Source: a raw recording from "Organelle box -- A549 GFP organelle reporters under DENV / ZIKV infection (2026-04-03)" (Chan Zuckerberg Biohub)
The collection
Live A549 human lung adenocarcinoma cells, each well carrying one GFP-tagged organelle marker, were imaged in 3D every 6 hours on a spinning-disk confocal, either uninfected or infected with dengue or Zika virus. With this marker there are 9 dengue fields (well C5), 9 Zika fields (D5) and 14 uninfected fields (A5, B5). Fields of one well may overlap and are not independent replicates.
This movie: one field of well C5, dengue virus infection. Left, GFP-tagged GOLGA2, a Golgi apparatus marker, as a maximum projection that may not span the whole cell depth, reduced in size, gamma 0.7; the brightest parts can saturate. Right, label-free phase, one plane. 0.352 µm per pixel. Only 4 frames, at 0, 6, 12 and 18 h after the first frame; filming began a few hours after virus was added, dose not given. No channel reports which cells are infected. Cells can move, divide or detach unseen between frames. Bleaching, drift and focus are not corrected. Nobody chose this field for what it shows.

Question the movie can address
Do the Golgi marker's distribution and brightness, and the cells' appearance in phase, change over 18 h in the dengue well, and how does this compare with the uninfected and Zika wells?

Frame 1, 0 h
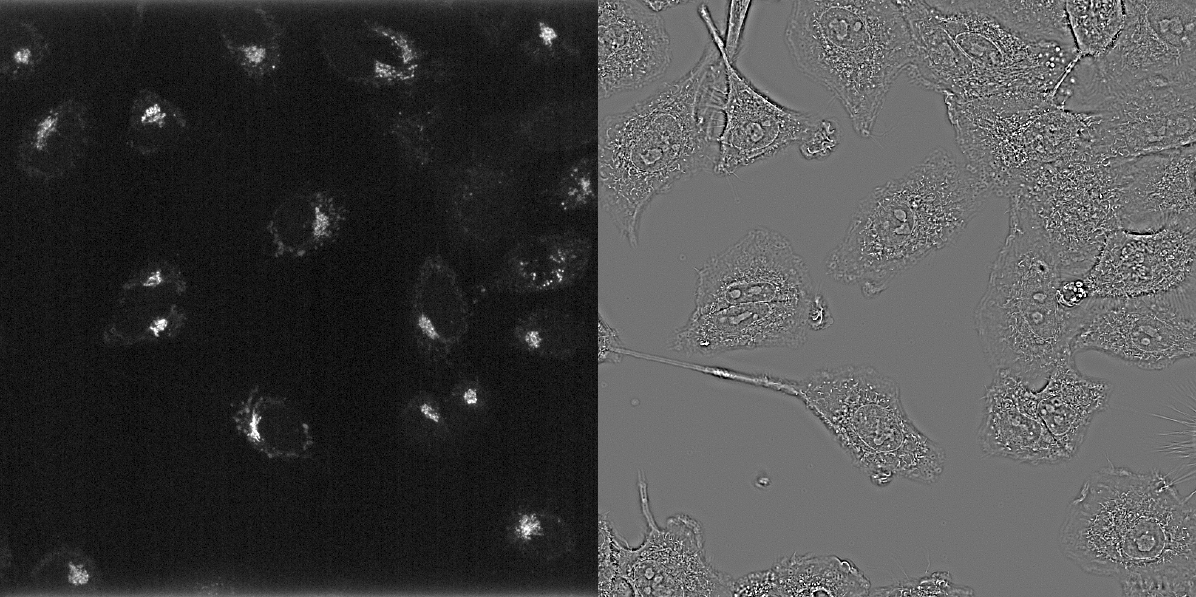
GOLGA2 (GM130) is a matrix protein on the cis face of the Golgi, where it helps tether vesicles arriving from the ER and link stacks into a ribbon. In interphase cells, dynein normally gathers those stacks along microtubules toward the centrosome, beside the nucleus. Dengue depends on this route: from other work, its RNA replicates on remodelled ER membranes, virions bud into the ER, and furin matures them in the trans-Golgi before release. The experiment asks whether that load, or the cell's response to it, loosens, disperses or dims the Golgi.

At this point, a few hours after virus was added, most cells keep a polarised Golgi: GOLGA2 forms one compact, granular cluster against one side of the nucleus. Organisation already varies, though. Some cells extend fainter beaded elements around the nuclear rim, and one in the crowded group carries scattered puncta without a dominant cluster. That could reflect cell-cycle stage, stress, expression level or early infection; a single frame cannot separate these, and no channel identifies infected cells. In phase, cells are mostly flat and spread, with clear nuclei and nucleoli; a few trail long, thin processes, and small blebbed bodies sit beside some cells. This is the baseline, with no widespread cell rounding or death.

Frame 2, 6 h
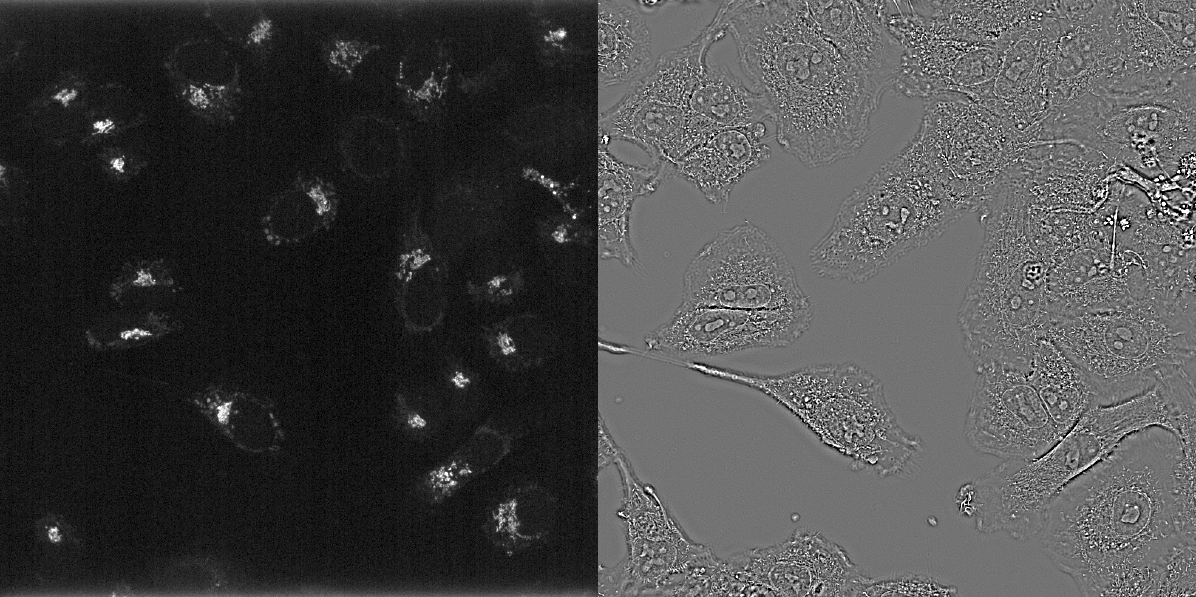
At least one cell is probably dying, while the Golgi of most others only remodels. Over the crowded group, a cell has collapsed into refractile strands and blebs, and its GOLGA2 is pulled out along them as a string of puncta. Two cells there had scattered GOLGA2 at baseline, so one of them may be the source, though 6 h is too long to trace it. Sporadic death occurs in uninfected cultures too, so this need not be dengue.

Elsewhere most cells still gather GOLGA2 into one juxtanuclear cluster, with no obvious general dimming. The spread cell beside the crowded group, if it is the same cell, now carries its Golgi at the opposite end of its oval nucleus, in looser clumps. Because the stacks follow the centrosome along microtubules, that probably reflects repolarisation or nuclear rotation, with partial loosening of the ribbon. The cell with the long process keeps a compact Golgi facing that process, plus the faint rim elements it had at baseline.

An elongated cell now among the lower group has a cluster split into coarse pieces, but with no clear earlier match it cannot be called newly fragmented. Early infection could loosen some Golgi, but migration and normal variation explain this equally well.

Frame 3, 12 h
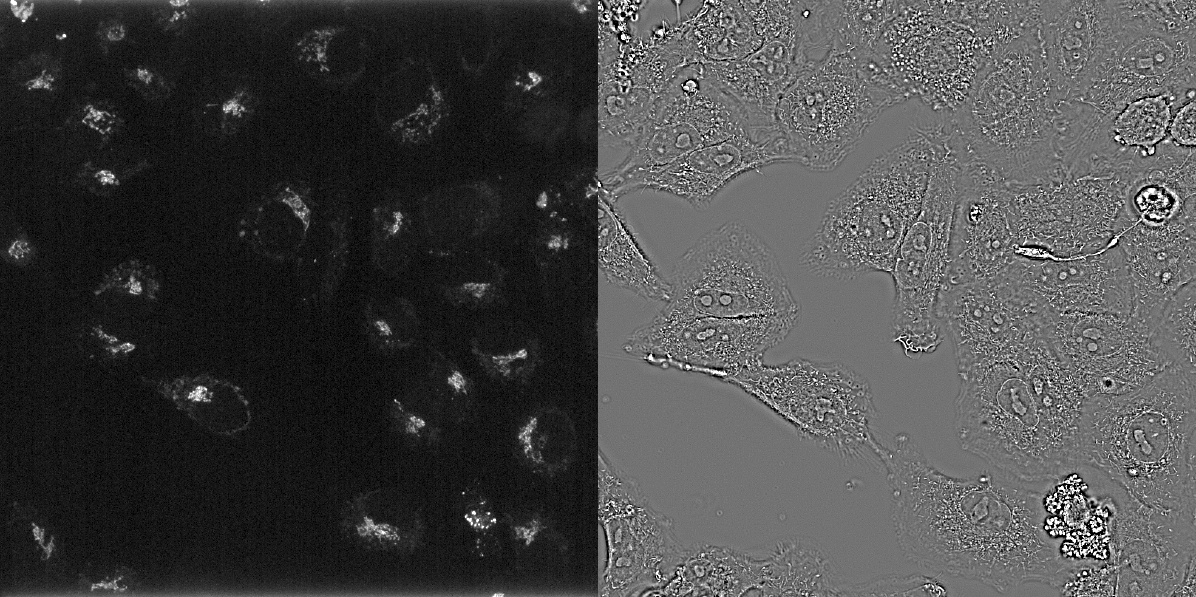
Death is now clear in more than one cell. Beside the lower group, a cell has contracted into a cluster of blebs around its nucleus; its GOLGA2 has broken into bright, rounded puncta, most still clumped against the nucleus and a few scattered among the blebs. This looks like apoptosis: in other cells, caspases cut several golgins and the Golgi is dismantled (PMC4635215), while actomyosin contraction drives blebbing. It may be the elongated cell with coarse Golgi pieces at 6 h, which lay close by, but a 6 h gap cannot prove that. In the crowded region, a second cell has rounded into a refractile body on a long tether, with its GOLGA2 in a few separate lumps; it too is probably dying. Dengue could have triggered both, yet occasional apoptosis also occurs without virus.

The two compact cells lying side by side nearby are different. Their GOLGA2 is only a faint haze, like that of a spread cell seen there at 0 and 6 h, so they are probably its daughters just after division.

Most spread neighbours keep a clustered or ribbon-like Golgi, so dispersal is confined to individual cells. The migrating cell has shortened its long process, from at least 70 µm to about 40 µm, but still holds a compact Golgi at its base, with faint rim elements, so this arrangement has persisted for 12 h.

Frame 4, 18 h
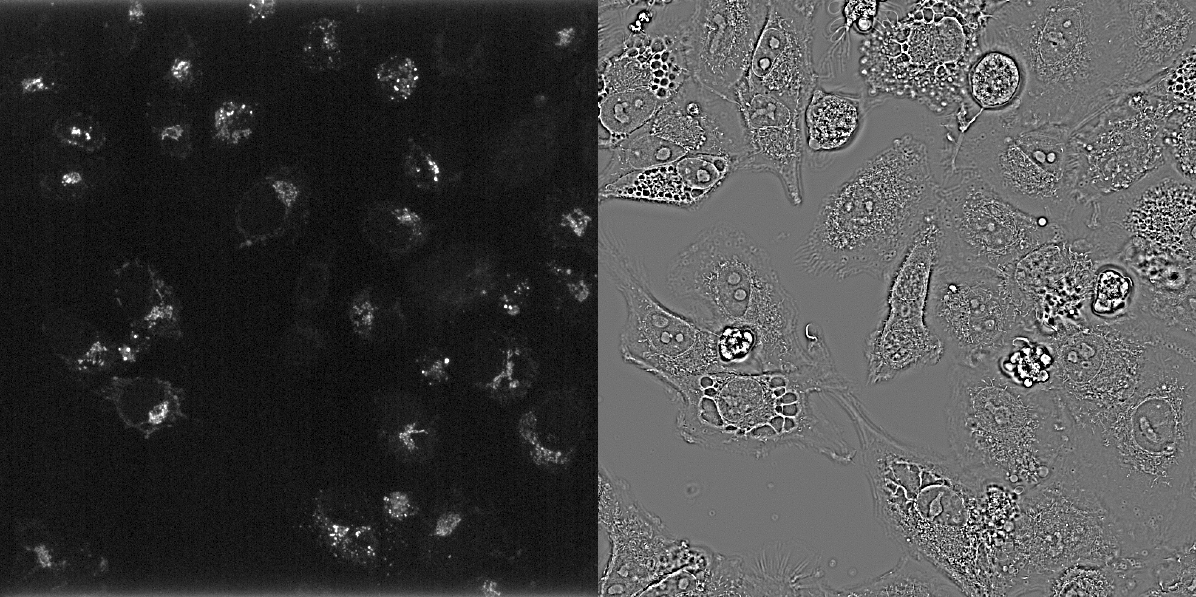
Over these 6 h, several cells have become heavily vacuolated: large clear compartments, mostly about 3 to 9 µm across, crowd around the nuclei of at least seven spread cells. Swollen ER fits, because dengue remodels that membrane and Zika causes ER-derived vacuolation and paraptosis-like death in other cells (PMC6971992). Swollen endosomes or macropinosomes are alternatives without an ER marker. Two other fields of this dengue well hold similar cells at this time and two uninfected fields hold none, so infection is the likely cause, though which cells are infected is unknown.

Golgi dispersal does not strictly follow vacuolation. The cell ringed by vacuoles, probably the migrating cell, keeps a compact GOLGA2 cluster, with its faint elements now drawn into strands along the partitions between vacuoles. Two vacuolated neighbours at the edge of another group, and a finely vacuolated cell in the crowded region, also stay clustered. In the lower vacuolated cell the ribbon has loosened into coarse, scattered puncta, and the large one behind the gap, already loose at 12 h, remains so.

More cells are rounded or blebbing. The blebbing ones, with lumpy GOLGA2, are probably dying. One smooth round cell with GOLGA2 puncta spread evenly through it is more likely mitotic; rounded cells with a punctate Golgi also occur in the uninfected wells. Many spread cells still hold a juxtanuclear Golgi, so the damage is patchy.

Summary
GOLGA2 helps hold cis-Golgi stacks together, and microtubule motors gather them beside the nucleus. Dengue uses this route to mature and release virions. At 0 h, most cells kept a compact juxtanuclear Golgi, with some variation between cells. At 6 h, individual clusters had moved or loosened, as ordinary migration can explain, and one cell in the crowded group had collapsed with its GOLGA2 drawn into a string of puncta. At 12 h, a cell in the lower group was blebbing, with GOLGA2 in rounded puncta around a remaining clump, and another was a refractile round body, both probably dying; a neighbouring pair was probably newly divided. By 18 h, large clear vacuoles filled at least seven spread cells, and more cells were rounded or blebbing. Some vacuolated cells kept a compact Golgi, whereas the lower one had a loosened, scattered Golgi. The system thus moved from a mostly healthy population to patchy vacuolation, death and Golgi dispersal, with many cells still looking normal. Vacuolation in other fields of the dengue well, and none in two uninfected fields, makes dengue the likely but unproven cause.

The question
Phase gives the clearer answer. Strongly refractile or vacuolated material rises from 0.15% of this field at 0 h to 4% at 18 h. It reaches 2 to 4% in two other dengue fields and about 5% in one Zika field, but stays below 0.7% in two uninfected fields. Vacuolated cells like these appear in all three dengue fields and in neither uninfected field; the Zika field shows mainly blebbing, with less regular clear spaces. Uninfected cells almost close their gaps (46 to 5% and 33 to 2% cell-free area), whereas filling stalls in the three dengue fields after 6 to 12 h, leaving about 19 to 35% open; the Zika field ends at 10%.

GOLGA2 distribution changes modestly. Distinct pieces per Golgi rise from about 1.5 to 3.3 here, and end near 2 in the other dengue and Zika fields. The uninfected fields end at about 1.1 and 2, so only this field clearly exceeds them, and rounded or dying cells contribute. Brightness is unresolved: the typical signal per Golgi falls by about a quarter here, much as in uninfected fields (20 to 34%). It falls 34 to 60% in the other infected fields, but one uninfected field dimmed to a third and recovered, so focus or projection depth can mimic this. One dengue well, one Zika well and few fields, without an infection marker, cannot separate virus from well effects.

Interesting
1. Vacuolation appears late and in only some cells. At 12 h a coarsely granular cell lay where a vacuolated cell sits at 18 h, but granular cells also occur in an uninfected field, so granularity is at best a weak precursor. Patchiness could reflect unequal infection. Test with minute-scale imaging, ER and endosome markers, dextran uptake, and dengue NS3 or dsRNA staining.

2. Golgi compactness can survive vacuolation. The probable migrating cell keeps its cluster at 18 h, and its faint GOLGA2 elements follow the partitions between vacuoles; vacuolated cells in two other dengue fields also include some with compact Golgi. Vacuoles may squeeze peripheral Golgi or ER-associated marker into remaining cytoplasm without unlinking the ribbon. In Vero, BHK-21 and C6/36 cells, GM130 was dispersed 48 h after dengue or Zika infection (PMC8648732), so the Golgi here may be seen before that stage. Test with endogenous GM130, TGN46 and ER co-staining, plus electron microscopy.

3. Rounded cells with punctate GOLGA2 at 18 h could be dying or mitotic, since the Golgi disperses in both. Smooth round cells and rounded pairs with punctate GOLGA2 also occur without virus, whereas blebbing cells accumulate mainly in the infected fields. I am unsure of the proportions. Test with a DNA dye, phospho-histone H3 and a caspase-3 reporter, with and without caspase inhibition.

